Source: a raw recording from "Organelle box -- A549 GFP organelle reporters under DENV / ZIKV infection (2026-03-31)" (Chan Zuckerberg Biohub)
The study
Live A549 human lung adenocarcinoma cells, each well carrying one GFP-tagged organelle marker (six in all), were imaged in 3D every 6 hours on a spinning-disk confocal. There were two uninfected wells, one Dengue-virus well and one Zika-virus well per marker. The collection allows organelles and cell shape to be compared over time with and without infection.

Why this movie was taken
It is one field of uninfected control well B5, one of 18 uninfected fields with this marker (wells A5 and B5); 9 Dengue and 9 Zika fields match it. It was not chosen for what it shows and may be uneventful. Left: GFP-tagged CLTA, a marker for clathrin-coated vesicles, as a maximum projection that may not span the cells' whole depth. Right: label-free phase of the same field, one plane. Scale 0.352 µm per pixel. Only 4 frames, at 0, 6, 12 and 18 h after the first frame; cells can move, divide or detach unseen between them. Fluorescence has gamma 0.7 and fixed contrast; the brightest parts can saturate. Bleaching, drift and focus are not corrected. Fields of one well may overlap and are not independent replicates.

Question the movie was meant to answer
Without virus, how do the CLTA signal's distribution and brightness, and the cells' number, shape and position, compare across the four time points?

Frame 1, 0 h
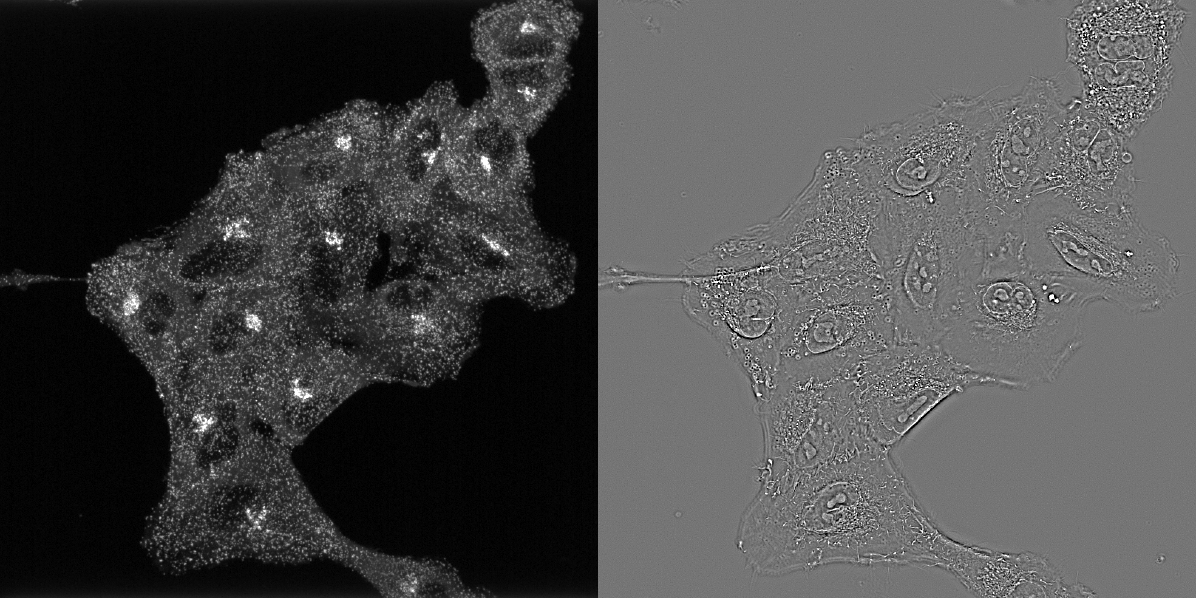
These A549 cells are using clathrin at two main sites: the cell surface, where coats bend membrane into endocytic vesicles, and the trans-Golgi/endosome region, where they sort cargo such as lysosomal enzymes. CLTA is a clathrin light chain, bound to the heavy chains that form three-legged triskelions. In other cell lines a coated pit lasts about a minute and a flat plaque several minutes (PMC2731173), so frames 6 h apart can only show the steady-state pattern. Dengue and Zika commonly enter by clathrin-mediated endocytosis; this uninfected well shows how that pattern and the cells change without virus.

At the start, about 15 cells form a spread, cohesive island covering some 41% of the field, with a small gap inside. Each has fine CLTA puncta across its body and out to its thin margins, probably mostly coated pits and vesicles, though a projection cannot separate surface from interior. Nearly every cell also has one bright cluster beside its nucleus, probably trans-Golgi and nearby endosomal clathrin. The diffuse haze probably includes unassembled triskelions, and nuclei are darker. No cell is clearly rounded for mitosis, but two compact, granular cells at the upper tip are probably recent sisters: their nuclei lie against a straight shared border, with a CLTA cluster on the outer side of each. One cell stretches away from the island's lower end. A thin process joins the opposite flank; it thickens away from the island, so it probably belongs to a neighbour outside the field.

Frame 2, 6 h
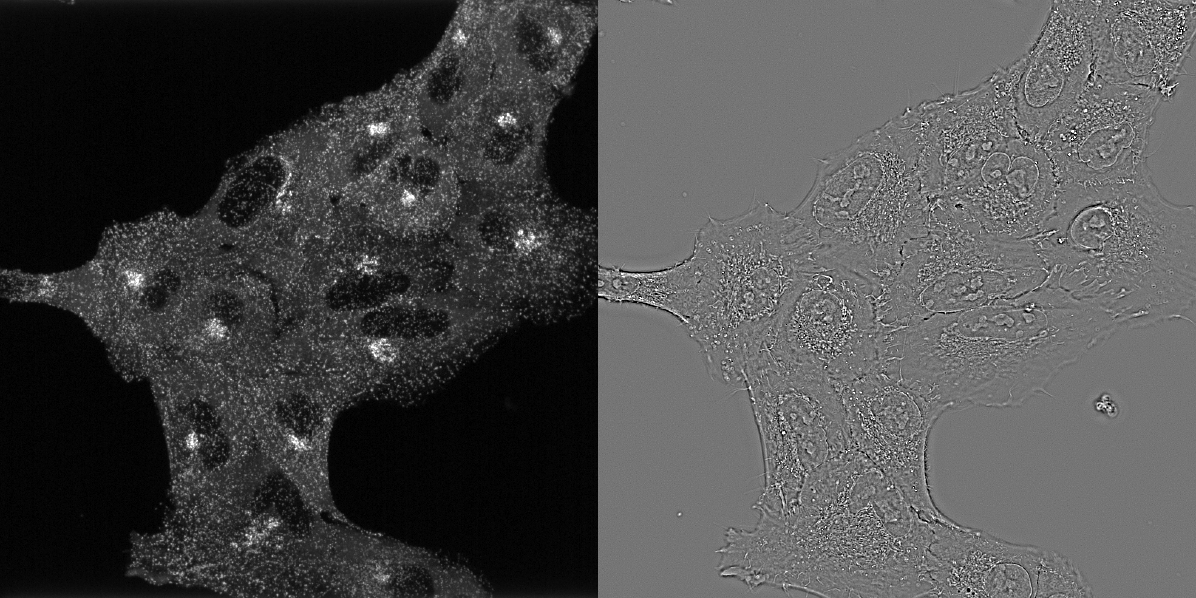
The A549 cells have rearranged within the island and spread further while keeping their clathrin in the same two pools. The interior gap has closed, probably because neighbours spread into it, and the upper end is now a broad, flatter sheet in which the tight sister-like pair is no longer recognisable. The thin process on the flank has become a thick bridge containing its own CLTA cluster, with nucleolus-like bodies just showing at its outer end, as expected if it belongs to a neighbour outside the field. That cell is enough to account for the small rise to about 16 clusters; no mitosis is visible, although one could have been missed. The island now covers about 49% of the field against 41%, so spreading outpaced the gain in cells.

CLTA clusters remain beside the nuclei, as expected if trans-Golgi and endosomal clathrin stays near the microtubule-organising centre while cells move. On the upper margin one is drawn as a crescent along a large oval nucleus, about 30 × 19 µm; another sits against a lobed nucleus in a compact cell. Peripheral puncta persist, and nuclei stand out more. Mean CLTA signal per cell area is about 9% lower and the clusters about 10% dimmer. Every other field compared dims too, in infected as well as uninfected wells, so bleaching or spreading is likelier than a change particular to these cells.

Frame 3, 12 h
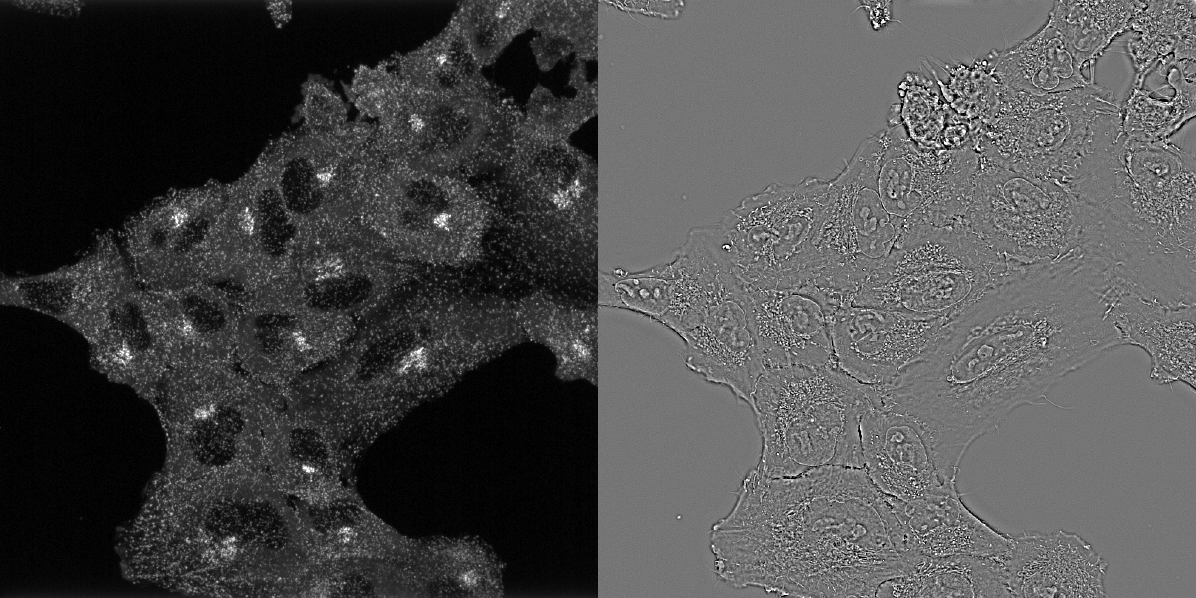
The A549 island has gained cells, probably through both division and migration: about 19–20 juxtanuclear CLTA clusters are visible, versus about 16, and the island covers about 56% of the field. Division is best supported just inside the upper margin. Near where one large nucleus of about 450 µm² lay at 6 h, two abutting nuclei of about 250 µm² each now sit, with CLTA clusters on their opposite outer sides. They are probably sisters, each with its own sorting compartment, although cell identity across 6 h is uncertain.

Further along that margin, two compact, high-contrast cells sit side by side with ragged edges. They retain surface-like puncta but lack a clear bright cluster, and similar cells border a new gap of about 370 µm² near the upper end. They could be daughters respreading before their Golgi, which disperses in mitosis and reassembles in the daughters (PMC11747491), has regathered; their bleb-like rims fit stressed or retracting cells equally well.

A cell has also entered on the right flank, touching the broad, thin cell at the lower free edge. Weak haze and sparse puncta in the flat cytoplasm there suggest less cytoplasm per area rather than clathrin loss. The compact cell that had the lobed nucleus probably persists, its cluster still nestled against the nucleus. The bridge nucleus has moved into view, supporting an arriving neighbour. Elsewhere the two-pool clathrin pattern is unchanged.

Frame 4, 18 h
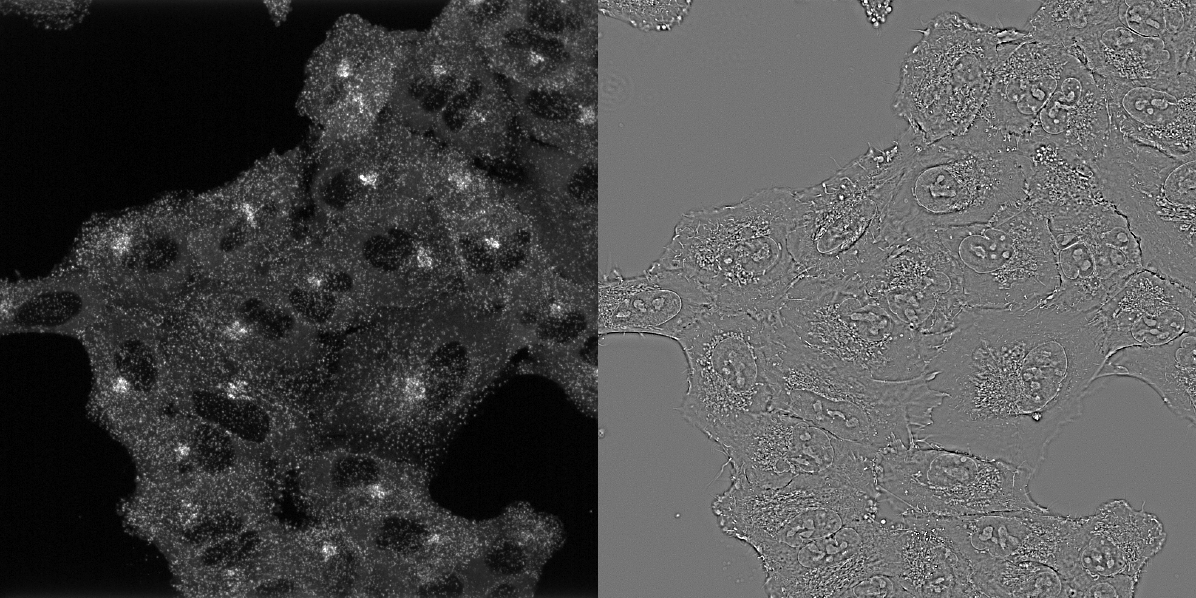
The A549 island is still expanding, with about 24 juxtanuclear CLTA clusters against 19–20 at 12 h and about 65% of the field covered, probably through division plus arrivals at its edges. Division is best supported in the lower cells: where one very large nucleus of about 530 µm² had a single cluster, two abutting nuclei of about 230 µm² each now lie, with CLTA clusters on their opposite outer sides. Near the upper margin, two more closely paired nuclei, each with its own cluster, may also be sisters.

Where the two compact, ragged cells sat, flattened cytoplasm now carries two nearby CLTA clusters, one tight and one loose, and the adjacent gap has closed. Respreading with Golgi reassembly fits, but only one nuclear outline is clear and no border separates the clusters, so a single cell, or a neighbour replacing the pair, remains possible.

The broad, thin cell probably persists in a less elongated form. Its cluster has loosened from about 11 × 6 µm to a dimmer, rounder patch of about 10 × 8 µm, and the phase-dense granules that flanked its long nucleus now gather around that patch on one side. Its Golgi and endosomes probably reorganised with cell shape. Lower cells have extended toward the open substrate, and a narrow cell-free gap of about 60 µm² has opened among them. Clusters are about 20% dimmer than at 0 h, much as in other fields, but puncta persist throughout, so growth and rearrangement without virus preserved the two-pool pattern over 18 h.

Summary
A549 cells use clathrin at the plasma membrane to form endocytic vesicles, and at the trans-Golgi and endosomes to sort cargo. Here CLTA marks both probable pools: fine puncta out to the cell margins and a bright cluster beside most nuclei. Individual coats turn over far faster than 6 h, so the lasting pattern reflects continual renewal.

At 0 h, about 15 cells formed a cohesive island, with a probable sister pair at its upper tip. By 6 h its interior gap had closed and the upper cells had joined a broader sheet. At 12 h, 19–20 clusters were visible, a cell had reached the right flank, and two compact, ragged cells lacked clear clusters. By 18 h, about 24 clusters were present, and flattened cytoplasm with two clusters occupied the ragged cells' place. The island probably grew by division plus migration. No mitotic figure was caught, but at 12 and 18 h pairs of abutting nuclei, with clusters on opposite outer sides, lay near where one nucleus about twice their size had been. Cells spread and changed shape while keeping both clathrin pools, so this rearrangement brought no obvious lasting change in CLTA organisation.

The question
Largely answered for this field. In all four frames, most cells keep peripheral puncta and a juxtanuclear cluster; the clearest exception is the compact, ragged cells at 12 h. Clusters rise from about 15 to 16, 19–20 and 24, an approximate cell count that includes arrivals, while the area covered rises from about 41% to 49, 56 and 65% of the field. After the extra spreading by 6 h, area therefore grew roughly in step with cell number. Cells stay mostly flat and adherent but change shape and position. Gaps closed between 0 and 6 h and between 12 and 18 h, and new ones opened by 12 h at the upper end and by 18 h among the lower cells.

Mean CLTA signal per cell area falls steadily, by about 20% over 18 h, and the clusters by about 21%. Five other fields, uninfected and infected, also dim (mean down 11–22%), so bleaching or culture-wide thinning is likelier than a change special to these cells; the movie cannot separate the two. Individual cells cannot be followed reliably across 6 h. One field cannot represent the well or show what virus changes.

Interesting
1. The ragged cells without clear clusters at 12 h, replaced by flattened cytoplasm with two clusters at 18 h, could be daughters regathering their Golgi and endosomal clathrin. Confidence is low, because only one nucleus is clear at 18 h and replacement by neighbours is possible. Imaging every 5–10 min with DNA and trans-Golgi markers, plus a death dye, would test this.

2. The broad, thin cell's cluster is a patch beside its long nucleus at 12 h and a wider, dimmer, rounder one at 18 h, when phase-dense granules gather around it. Its sorting compartments may reorganise with cell shape, perhaps around a gathering of lysosomes or lamellar bodies. Cell identity and granule type are uncertain. Frequent imaging with TGN46, LAMP1 and centrosome markers, with and without nocodazole, would test it.

3. The very large nuclei at 6 and 12 h (about 450 and 530 µm²) may be cells about to divide, since pairs of about 250 and 230 µm² each lie nearby one frame later. Confidence is moderate for the lower pair and lower for the upper, and polyploidy remains possible. At 18 h one cell instead has two nuclei, or a deeply lobed one, around a single cluster, which might be failed cytokinesis. DNA content, membrane labelling and frequent imaging would separate these and show whether clathrin load scales with ploidy.

